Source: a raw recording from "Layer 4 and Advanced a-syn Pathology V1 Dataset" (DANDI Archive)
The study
Alpha-synuclein preformed fibrils, which seed Lewy-like aggregates, were injected into mouse primary visual cortex (V1), and neuronal calcium was imaged in vivo to follow layer 4 activity at 3-6 months and, in another mouse line, an advanced stage of pathology.

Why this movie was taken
It is one of many runs in that collection, not chosen for its content. A live Scnn1a-Cre:GCaMP8s mouse was imaged by two-photon in V1, 3 months after injection; the file does not say whether it received fibrils or was a control. The run is labelled DG, read as drifting gratings; stimulus times are not stored. GCaMP8s, mainly in layer 4 excitatory neurons, brightens when they fire; it does not label aggregates. Left: fluorescence, fixed contrast. Right: same field, dF/F above each pixel's 30th percentile, 0% (black) to +36% (white); fine speckle is noise, embossed edges are tissue motion. Raw frames 770-1369 of 1500 (10 Hz), 4 averaged per movie frame, so 0.4 s each, 0-59.6 s of the clip. Rigidly aligned, smoothed, downsized; no bleaching correction stated. Scale not recorded; orientation may be rotated or mirrored.

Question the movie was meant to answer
Which labelled cells or regions, if any, change in fluorescence during the visual stimulation run, when, and are changes isolated or shared?

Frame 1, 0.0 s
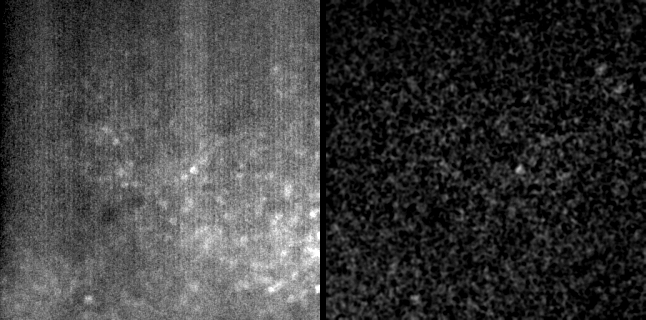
Layer 4 excitatory neurons in mouse V1 receive visual input from the thalamus, combine it with input from neighbouring cortical cells and pass it on, largely to layer 2/3. When one fires, voltage-gated channels admit calcium, which binds GCaMP8s and brightens the cell; the signal fades as calcium is pumped out or sequestered. In healthy V1, drifting gratings drive different neurons according to orientation, direction and receptive-field position, while running and arousal can raise or lower activity across many cells together. Alpha-synuclein aggregates could disturb this by impairing synapses or altering excitability, but this animal's treatment is unknown and aggregates are unlabelled, so the run can show only how its neurons behave.

At the start the network is mostly quiet, with activity confined to a few cells. One compact, soma-sized spot near the middle of the field stands clearly above its own baseline and coincides with a bright labelled body, so this neuron has probably fired within the last second or so. Weaker rises mark two spots in the sparsely labelled region and one at the opposite margin. The densely labelled cluster is bright in raw fluorescence yet near baseline in dF/F, so its brightness reflects indicator level, resting calcium or focus more than current firing.

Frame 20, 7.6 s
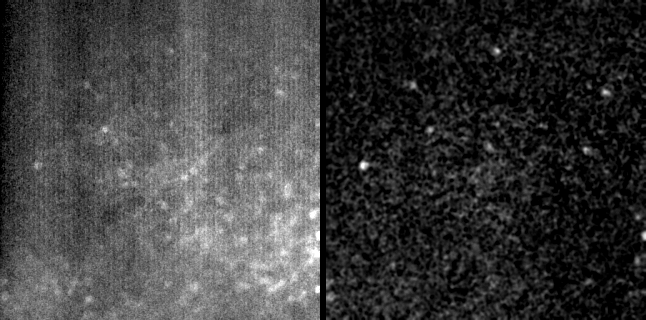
The network moves from near silence to sparse firing that passes from one group of neurons to another. The central neuron's transient is gone within about a second, and only a few weak rises follow. A neuron above the dense cluster starts first, at 4.4 s, and becomes the brightest cell. At 5.2 s three adjacent somata at the edge of the sparse region join it, with a fainter cell. By 6.4 s the trio is back near baseline, so its burst was brief. A widely scattered set has risen from 5.6 s, and the first neuron outlasts the trio, declining slowly. Most of these cells are still lit at 7.6 s but fading, except the isolated cell at the sparse margin, which probably kept firing.

Shared timing among neighbours suggests common thalamic or local input, and the change of group would fit a new grating direction or phase. The brain is also slightly displaced from 4.4 to 6.0 s, so the animal probably moved, and arousal may have helped recruit these cells. Their signals outlast the displacement, which favours real firing. In other mouse V1 recordings, running raises layer 4 excitatory activity during gratings (PMC5030095). The dimming at 1.2 s is several times deeper where labelling is dense than in nearly unlabelled tissue, so quieter dendrites and axons are as possible as a focus or illumination change.

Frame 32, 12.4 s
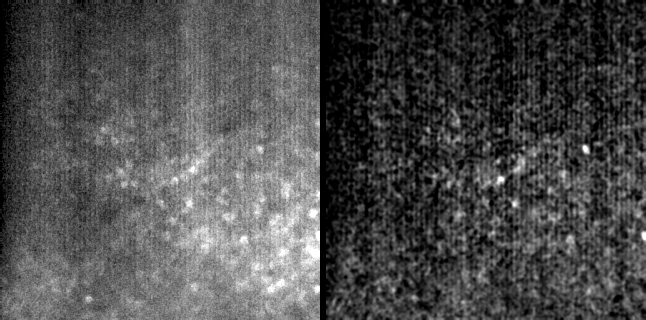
Scattered firing narrows to very few neurons, then a different group probably becomes active. The cell at the sparse margin has largely faded by 8.4 s, so its firing soon stopped; it brightens again more weakly at 10.4-10.8 s. Another neuron on the opposite side of the sparse region, already active among the scattered set, strengthens to a peak at 8.4 s and stays above baseline until 10.8 s. GCaMP8s usually decays in well under a second, so this cell probably fired repeatedly. Its neighbours do not share that time course, which suggests cell-specific drive or tuning.

At 12.4 s the neuron that led the firing near 5 s brightens strongly again, with two compact somata nearer the middle. The fixed stripes and a line-like process also appear in dF/F, because the brain has shifted again, much as it did when this neuron last fired. The animal probably moved, so movement may contribute to the rises, and the arousal that accompanies movement may also have recruited these cells. The general rise therefore does not establish a population response. Likewise, the dimming at 9.2 s spans raw background and need not mean network silencing.

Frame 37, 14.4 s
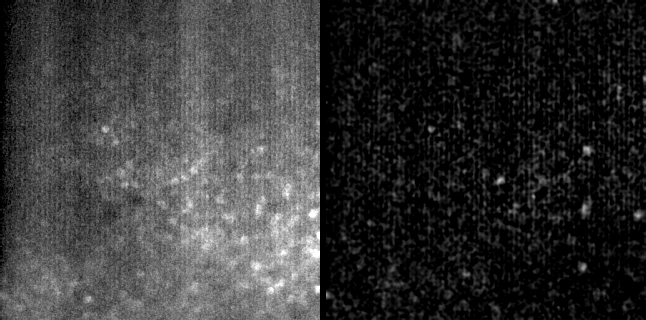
The network produces its broadest shared event so far, as neurons join in sequence and drop out at different rates. The neuron brightening strongly at 12.4 s and its partner near the middle stay lit through 14.0 s. At 12.8 s several others join abruptly, including cells in the densely labelled cluster, which had been mostly quiet. Two of the late joiners fade quickly, one by 13.2 s and another by 13.6 s, whereas the middle neuron holds and probably kept firing. Two neighbours in the sparse region rise only at 13.6 s, and a marginal cell strengthens until 14.0 s.

The somata stay bright at 13.2 s, when the striping and general haze have eased, so real firing now looks more likely than movement for the 12.4 s rises. The stripes return from 13.6 s, so the brain stays slightly displaced through most of the event. Both broad recruitments so far, this one and that near 5-6 s, have come with such a shift. That makes arousal linked to the animal's movement a good candidate for shared drive, with each cell's tuning or excitability setting when it joins. A grating that coincided with movement would look the same without stimulus times. By 14.4 s the event is waning, though simultaneous field-wide dimming exaggerates the final drop.

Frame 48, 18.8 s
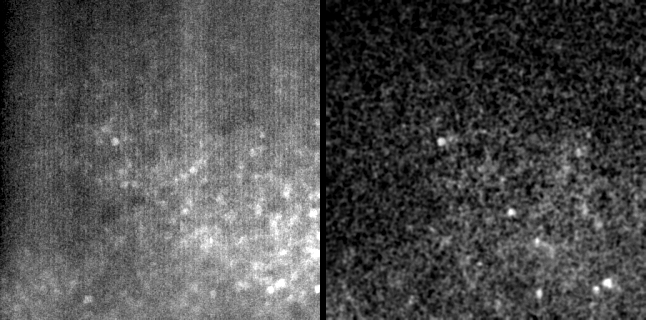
The shared event collapses, one neuron then fires almost alone, and a new scattered group follows. By 15.2 s most of the earlier cells have returned near baseline. At 16.0 s a neuron just beside one of them lights up with a cell nearer the middle and, weakly, two in the dense cluster. Only this neuron stays bright through 17.2 s before fading at 18.0 s, long enough to suggest repeated spikes. It stands out even as the field dims around it, so its activity is not a brightness artefact.

At 18.8 s at least five other somata rise together, two of them adjacent in the dense cluster. In the sparse region one neuron brightens while its close neighbour, lit at 14.4 s, does not, suggesting that nearby cells have different tuning or drive. A haze also spreads through the labelled region; active dendrites and axons could contribute, but focus or illumination could too. A new stimulus fits this switch, as does spontaneous activity.

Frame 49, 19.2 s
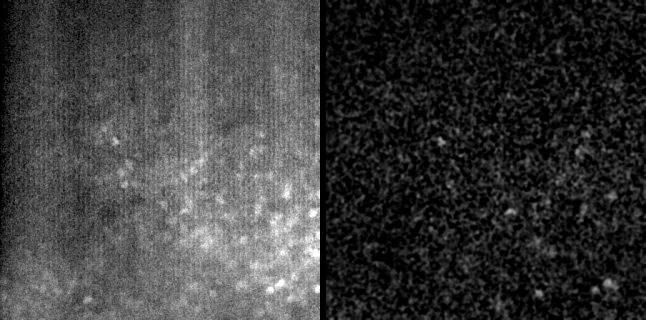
The group that fired together at 18.8 s begins to decline, so its activity was a brief shared burst rather than sustained firing. Within 0.4 s the central neuron and the sparse-region neuron each lose about a third of their rise above the surrounding tissue, another cell a quarter or so, and the adjacent pair in the dense cluster weakens while remaining visible. A fall of this size fits GCaMP8s releasing calcium as the cells clear it, although a few late spikes could slow it. No comparably strong new group replaces them.

The near-common fall fits the end of a short shared input, visual or spontaneous. The fall looks steeper than it is because the haze vanishes at the same time. The haze drops by about 9% of background where labelling is dense, but only 1-2% in nearly unlabelled tissue. Active dendrites and axons of labelled neurons therefore remain a good explanation for it, although a focus change, or an illumination change diluted by unlabelled background, could contribute. The central neuron's signal becomes crescent-shaped, suggesting slight tissue movement, so its exact decay rate cannot be read from this step.

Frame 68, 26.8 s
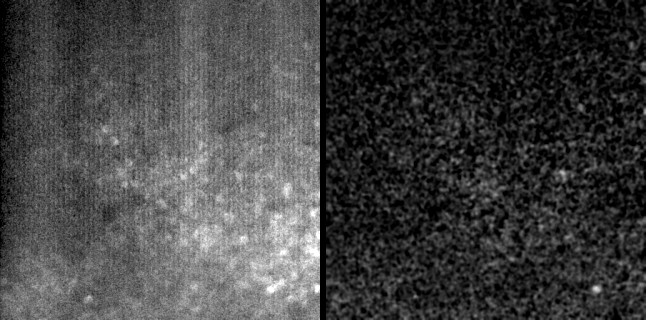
The network returns to sparse, mostly single-cell firing, and one neuron in the dense cluster fires repeatedly. This cell was the weaker of the adjacent pair glowing at 19.2 s. It brightens at 22.8 s, peaks at 23.2 s, is nearly back to baseline at 24.4 s, and brightens again at 26.8 s. Its stronger partner rises weakly at most, so the two probably differ in tuning or local drive. In the upper part of the labelled region, another neuron fires almost alone from 19.6 to 20.4 s and is gone by 21.2 s. It loses most of its signal within 0.4 s of its last bright moment, so its earlier plateau probably reflects repeated spikes rather than slow calcium clearance. The weaker spot near it at 26.8 s is slightly displaced and probably a neighbour.

Haze rises around both bursts of the dense-cluster cell and is strongest where labelling is dense. Another haze peak at 24.0 s comes with a brief shift of the brain and little somatic firing, so haze does not by itself mean that many cells spike. Synchronous dendrites and axons driven by a repeating stimulus would fit, as would spontaneous waves. The deep dimming near 21.2 and 25.6 s also darkens raw background, so focus or illumination may contribute, and it could hide weak firing.

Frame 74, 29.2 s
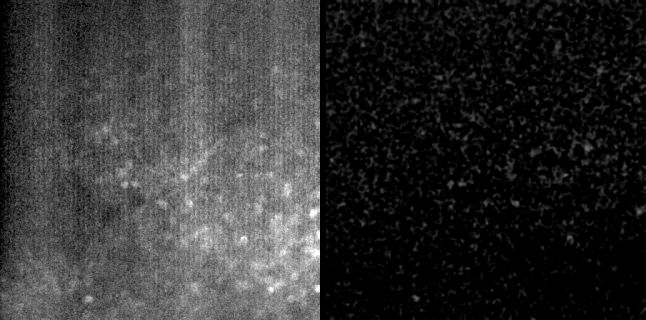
Firing passes from the single dense-cluster neuron to two side-by-side neurons at the edge of the sparse region, then to a wider scattered group. The dense-cluster cell fades by 27.6 s, so its second burst was short, though it glows weakly again at 28.0-28.8 s. The adjacent pair are two of the trio that fired together at 5.2 s. They begin to glow at 27.2 s and are clearly bright together at 28.0 and 28.8 s. Repeated joint activity suggests shared thalamic or local input, unlike the neighbours that earlier fired separately. The pair's dip at 28.4 s coincides with field-wide dimming, so this may be one continuous response rather than two bursts.

At 28.8 s several distant somata join, and at least three of them also fired in the 12.4-14.4 s event. This time the brain is not visibly displaced, so the cells' rejoining does not depend on movement; common visual or spontaneous drive would fit. Haze peaks at 27.2 s with few strongly active somata and is weaker when the group lights up, so it does not simply track this group's firing. At 29.2 s the background darkens most where labelling is dense, but several somata remain distinct in raw fluorescence; reduced neuropil activity or a focus change could contribute, and complete silencing is not established.

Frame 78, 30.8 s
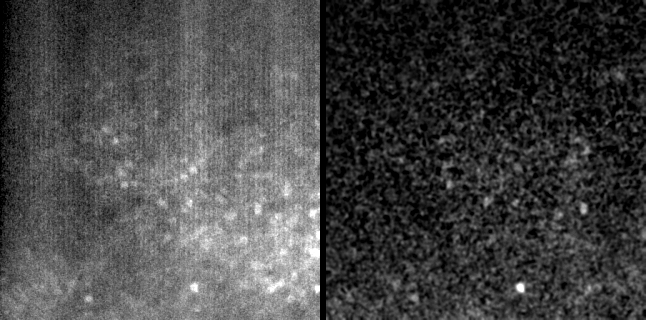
Two well-separated neurons begin firing together and keep going while most of the network stays quiet. At 30.0 s a neuron beside the dense cluster, only faint in raw fluorescence at 29.2 s, brightens abruptly, and a second near that cluster's upper edge rises more weakly. Both stay lit through 30.4 and 30.8 s, longer than a brief GCaMP8s transient would usually last, so they probably fired repeatedly. Shared tuning to a visual stimulus would explain the joint onset across distance, but coincident spontaneous firing remains possible. By 30.8 s several somata nearer the middle and in the sparse region also glow, though weakly, so their recruitment is less certain.

Haze returns at 29.6 s before either neuron is clearly active, drops at 30.4 s while both hold, then recovers by 30.8 s. Raw background follows these swings, suggesting focus or illumination changes, with any neuropil contribution unresolved. The pair's persistence through the dimming makes their activity convincing.

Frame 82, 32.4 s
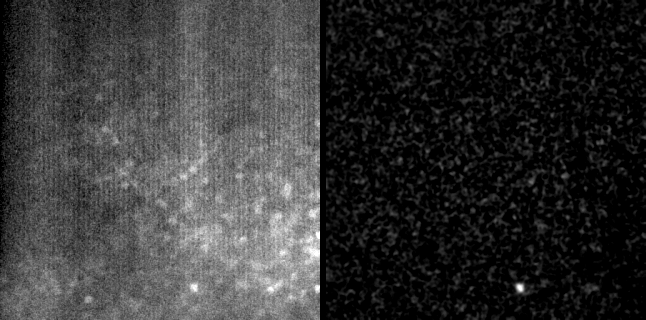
One neuron keeps firing while its distant partner drops out, so the two shared an onset but not a duration. The neuron beside the dense cluster has now been bright since 30.0 s, stands out in both raw fluorescence and dF/F, and dims only slightly by 32.4 s. GCaMP8s would normally have faded by then, so the cell is probably still spiking, though slow calcium clearance could prolong the signal. The partner near the cluster's upper edge weakens at 31.2 s, lingers faintly at 31.6 s and is lost by 32.0 s, which weakens the case for shared tuning.

The faint somata nearer the middle and in the sparse region do not build into a group response. A grating that strongly drives this one cell would fit its persistence, as would intrinsic bursting; a single cell cannot indicate synuclein-related hyperactivity. Background dims by 32.4 s, most where labelling is dense, so weak firing elsewhere may be hidden.

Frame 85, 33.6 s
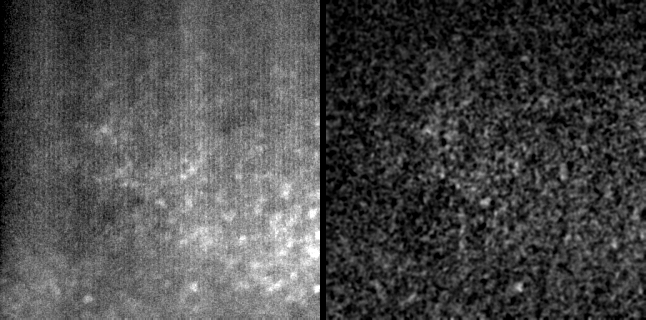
The neuron beside the dense cluster winds down to about half its peak but does not clearly stop, and no strong successor appears. Its signal drops from 32.4 to 32.8 s and again by 33.2 s. At 33.6 s it still stands about 17% above its surroundings, compared with about 36% at its peak, although general brightening makes it less conspicuous. Spiking has therefore probably slowed, while the cell pumps out or sequesters calcium. Complete silence is less likely, because the signal levels off between 33.2 and 33.6 s. The end of a preferred grating would fit the decline, as would adaptation or a weakening intrinsic burst.

Another soma near the dense cluster glows faintly at 32.8 and 33.2 s, then is lost in the haze; a different one nearer the middle emerges at 33.6 s. Both are weak, so firing is uncertain. The haze at 33.6 s is much stronger in labelled tissue, but also reaches sparsely labelled tissue and raw background. Arousal-driven neuropil activity could contribute, as could a focus or illumination change; the somata do not show a population response.

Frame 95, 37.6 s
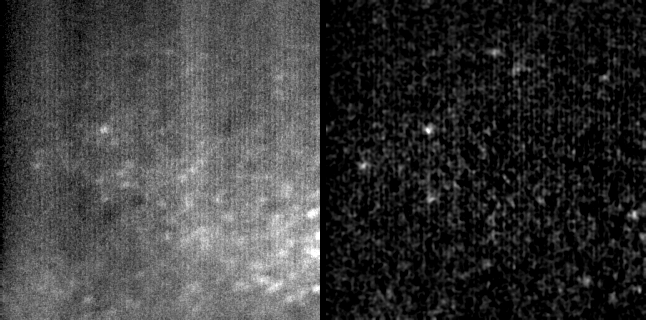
Firing shifts from the dense-cluster side to one persistently active neuron in the sparse region, then broadens into another shared event. The neuron beside the dense cluster holds at about half its peak until 35.2 s and is nearly gone by 36.4 s, so it stayed active for more than five seconds. The sparse-region neuron glows weakly until 34.8 s, strengthens by 35.6 s and stays bright from 36.0 to 37.6 s, so it probably spikes repeatedly. A new preferred grating could drive it, as could spontaneous bursting.

Its companions change: two close somata at the opposite margin at 35.6 s, one nearer the middle at 36.4 s, then the pair at the edge of the sparse region at 36.8 s. At 37.2 s about ten scattered neurons are active together, including the cell at the sparse margin. Several, including this cell and another in the upper sparse region, also joined the recruitment near 6 s. The brain is displaced from 34.8 to 37.6 s, as in the two earlier broad events, so arousal during movement may recruit a partly recurring group. Displacement alone is not enough: few cells fire between 34.8 and 36.0 s. Stripes and crescents make the weakest rises uncertain, but the brightest cells stay compact at 37.6 s, supporting real firing.

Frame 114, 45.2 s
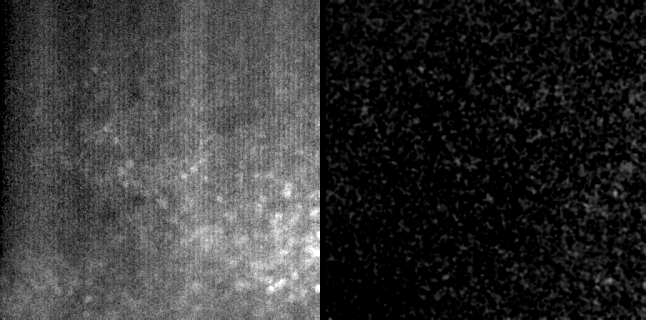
The network settles into its quietest stretch for some time, as the persistent sparse-region neuron stops firing and no strong group replaces it. That neuron and the cell at the sparse margin are still just visible at 38.8 s, although the whole field has dimmed, so both signals were real. They are lost by 40.0 s, when the background has partly recovered, so spiking has probably slowed or stopped and calcium has been cleared. A blank interval between gratings would fit, as would stimuli that drive these cells poorly or a less aroused state.

From 41.6 s another sparse-region neuron glows weakly and remains faint through 45.2 s, when a few dense-cluster somata also rise slightly. This could be low-rate firing, but the cell also becomes easier to see in raw fluorescence, so a small focus shift is possible. The 41.6 s haze brings no strong somatic response, again arguing against a population burst.

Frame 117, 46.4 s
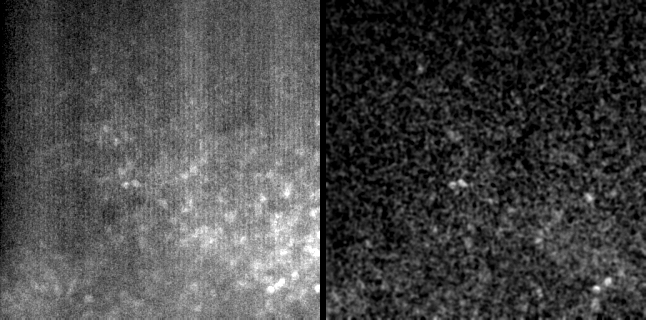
The quiet stretch ends as two separated pairs of neighbouring neurons and at least one other cell fire together. At 46.0 s the dense-cluster pair rises weakly and only a faint trace appears at the pair beside the sparse region. By 46.4 s both pairs are compact and bright, and a lone soma at the dense cluster's upper edge has joined. The sparse-side pair also becomes clearer in raw fluorescence, and these somata rise well above their surroundings, so firing is likely.

Near-synchronous recruitment within pairs and across distance fits a new grating driving similarly tuned cells, or a spontaneous or arousal-linked event. One dense-cluster soma was already faintly raised at 45.2 s, so the start may be less abrupt than it looks. The background brightens across the field, most where labelling is dense; neuropil input could contribute, but a focus or illumination shift would also enhance the rise. The faint sparse-region neuron does not build into a strong response.

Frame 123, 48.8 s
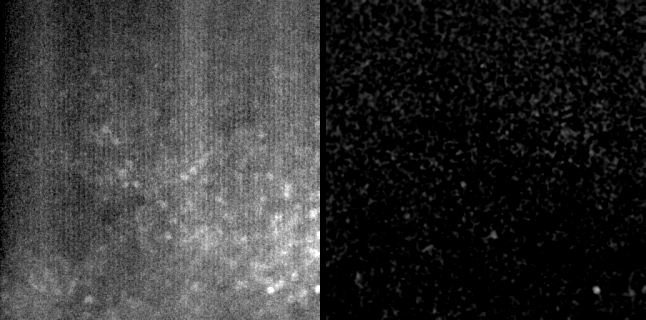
The joint burst breaks up into cell-specific firing. The sparse-side pair is almost lost by 46.8 s, and one of its somata flashes again at 47.6 s, so that response was brief and probably repeated. In the dense-cluster pair, one neuron stays bright from 46.4 through 48.4 s while its partner fades by 48.0 s. They shared an onset but not a duration, which suggests common input with different tuning or excitability, and the persistent cell probably kept spiking.

The lone upper-edge soma strengthens at 46.8 s, then fades. Streaks and a line-like process that frame suggest tissue movement, so the rise of a neighbour is uncertain. At 47.6 s a neuron nearer the middle brightens abruptly, holds through 48.0 s and weakens by 48.4 s. This same cell fired at about 4-5, 16 and 36-37 s, each time with different companions. It therefore responds repeatedly but does not belong to one fixed group. A grating that recurs could drive it, as could spontaneous firing, and its uneven intervals do not decide between them.

At 48.8 s the persistent neuron remains visible, and the middle one faintly, despite deep dimming that also affects raw background. Focus, illumination or quieter neuropil probably exaggerates their fall.

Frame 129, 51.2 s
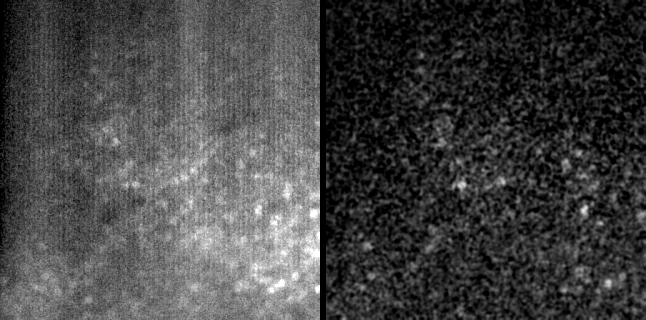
The network stays mostly quiet for about two seconds, then a scattered group rises abruptly. The persistent dense-cluster neuron weakens at 49.2 s and brightens again at 50.0 s, then fades and is lost by 50.8 s. The field brightens with it at 50.0 s, but this soma stands well above its surroundings, so it probably spiked again. The middle neuron leaves only a faint trace until 49.6 s.

At 51.2 s the dense-cluster neuron's immediate partner lights up instead, as do somata at the dense cluster's edge, in the sparse region and near the opposite margin. Almost none showed clearly 0.4 s earlier. A new grating reaching similarly tuned cells could recruit them, as could spontaneous or arousal-linked input; the partners' alternation suggests their tuning or drive differs. However, the line-like process also brightens and many bodies look sharper in raw fluorescence, so tissue movement or a focus shift may add to the weaker rises. Whether they persist will help separate firing from movement.

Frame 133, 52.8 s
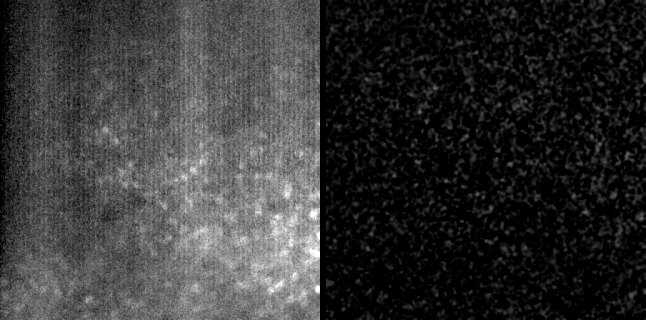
The group that fired at 51.2 s switches off quickly, and only a few neurons stay active before the network looks quiet again. By 51.6 s the dense-cluster partner has dropped to a weak, diffuse glow and most other members are lost, while one soma at the edge of the sparse region stays compact and bright before fading by 52.0 s. A neuron near the dense cluster's upper edge was only modestly raised at 51.2 s but remains traceable through 52.4 s, so it probably fired repeatedly. These compact signals outlast the line-like process's rise, favouring firing over movement in those two cells; the rises that vanished could be either.

Two close somata in the upper sparse region glow briefly at 52.0 s. At 52.4 s another beside the line-like process brightens in raw fluorescence too, although the field is dimming, so it probably spiked.

At 52.8 s no soma stands out. A stimulus pause could contribute, but the dimming also reaches background and may hide weak firing.

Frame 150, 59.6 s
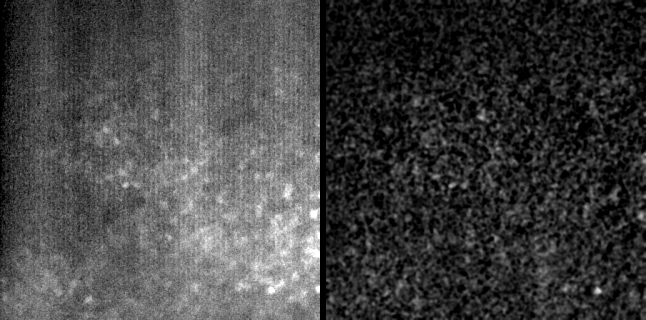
The network stays sparse to the end of the clip, and its clearest activity is one dense-cluster neuron that probably fires repeatedly. At 54.4 s two neurons, one above the middle of the labelled region and one in the densely labelled area, flash together for less than a second, while an upper sparse-region neuron glows weakly from 54.0 to 55.2 s. The dense-cluster neuron brightens at 56.4 s, peaks at 56.8 s, weakens by 57.6 s but stays traceable through the dimming at 58.4 s, and is bright again at 59.6 s. That outlasts a usual GCaMP8s transient, so renewed or continued spiking is likely. A neighbour farther up the cluster joins at 56.8 s and stays raised.

At 58.0 s this neighbour brightens most, and at least three more cells join, including one of the sparse-side pair. Most new joiners fade by 58.4 s, so this is a brief shared event; the brain is not visibly shifted, which favours common visual or spontaneous input over movement. Haze rises too, so neuropil input could contribute. A cell farther up the sparse region then flashes at 58.8 s and is still raised at 59.6 s.

Over the clip, small changing groups and single persistent cells fit differently tuned neurons receiving partly shared drive. Without stimulus times or treatment, neither grating responses nor synuclein effects can be established.

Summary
Layer 4 excitatory neurons combine thalamic and local cortical input; when they spike, calcium enters and GCaMP8s brightens until the cell clears it. Here the network fired sparsely, in small groups that kept changing. It was mostly quiet at 0 s. From 4.4 s one neuron, then three neighbours and a scattered set, fired in turn. The broadest event ran from 12.4 to 14.4 s, with staggered onsets. Five or more scattered neurons rose together at 18.8 s and declined over about a second. A dense-cluster cell fired around 23 and 26.8 s. One neuron beside that cluster was active from 30.0 to about 35 s, at half strength after 33 s and almost alone at 32.4 s. A sparse-region cell was prominent from 35.6 to 37.6 s, and about ten neurons were active together at 37.2 s, followed by quiet until about 45 s. Two neighbouring pairs fired at 46.4 s, another scattered group rose at 51.2 s, and a dense-cluster neuron was active from 56.4 s to the end, with a brief shared rise at 58.0 s. Differently tuned cells sharing some input would fit this pattern, but it could also be spontaneous.

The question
The movie answers this partly. Individual somata clearly change, and their activity is both isolated and shared. The best isolated example is the neuron beside the dense cluster at 32.4 s. Shared activity is broadest near 6, 13 and 37 s, and clear at 18.8 and 46.4 s. Neighbours often share an onset but not a duration. No region is convincingly active as a whole. Haze and dimming are several times larger in densely labelled tissue than in nearly unlabelled tissue, which fits activity in dendrites and axons, but focus or illumination changes over an unlabelled background are not excluded. Without stimulus times, none of these changes can be assigned to gratings, and without treatment, none to synuclein.

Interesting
1. The three broadest events each came with a small, sustained displacement of the brain (4.4-6.0, 12.4-15.2 and 34.8-37.6 s). About 7 of 37 tracked cells were active per time point then, compared with about 2 otherwise. The animal probably moved, and arousal may have raised shared firing. In V1, running increases layer 4 excitatory activity during gratings (PMC5030095). In somatosensory cortex of mice seeded with alpha-synuclein fibrils, activity and pairwise correlations during whisking were increased (PMC8643497), so movement is worth separating from treatment here. Confidence is moderate for the coincidence and low for its cause, with only three episodes; running and whisking records would test it.

2. Some partners recur. Five of the seven cells active at 18.8-19.2 s, including the dense-cluster pair, were active again at 46.4-47.6 s, compared with about two expected by chance. The sparse-side pair fired together at 5.2, 28 and 46.4 s. Yet the dense-cluster pair's time courses are almost uncorrelated over the minute, so these may be loose ensembles with shared tuning or connections. Confidence is low to moderate; test it with all 1500 frames, movement records and stimulus times.

3. The neuron beside the dense cluster is silent for almost the whole clip, then active for over five seconds. Strong selectivity with low resting fluorescence, or intrinsic bursting, could explain this. I am confident in the sustained signal, not its cause; repeated gratings, spontaneous recordings and targeted patch-clamp would separate them.

4. Several of the brightest dense-cluster bodies stay near baseline in dF/F, although one equally bright neuron fires more often than almost any other. Quiet bright cells could have high indicator expression, raised resting calcium or weak drive; steady firing could also hide in the percentile baseline. Confidence is moderate for the mismatch, low for its meaning. A second, calcium-insensitive label, varied stimuli and later aggregate staining would help.

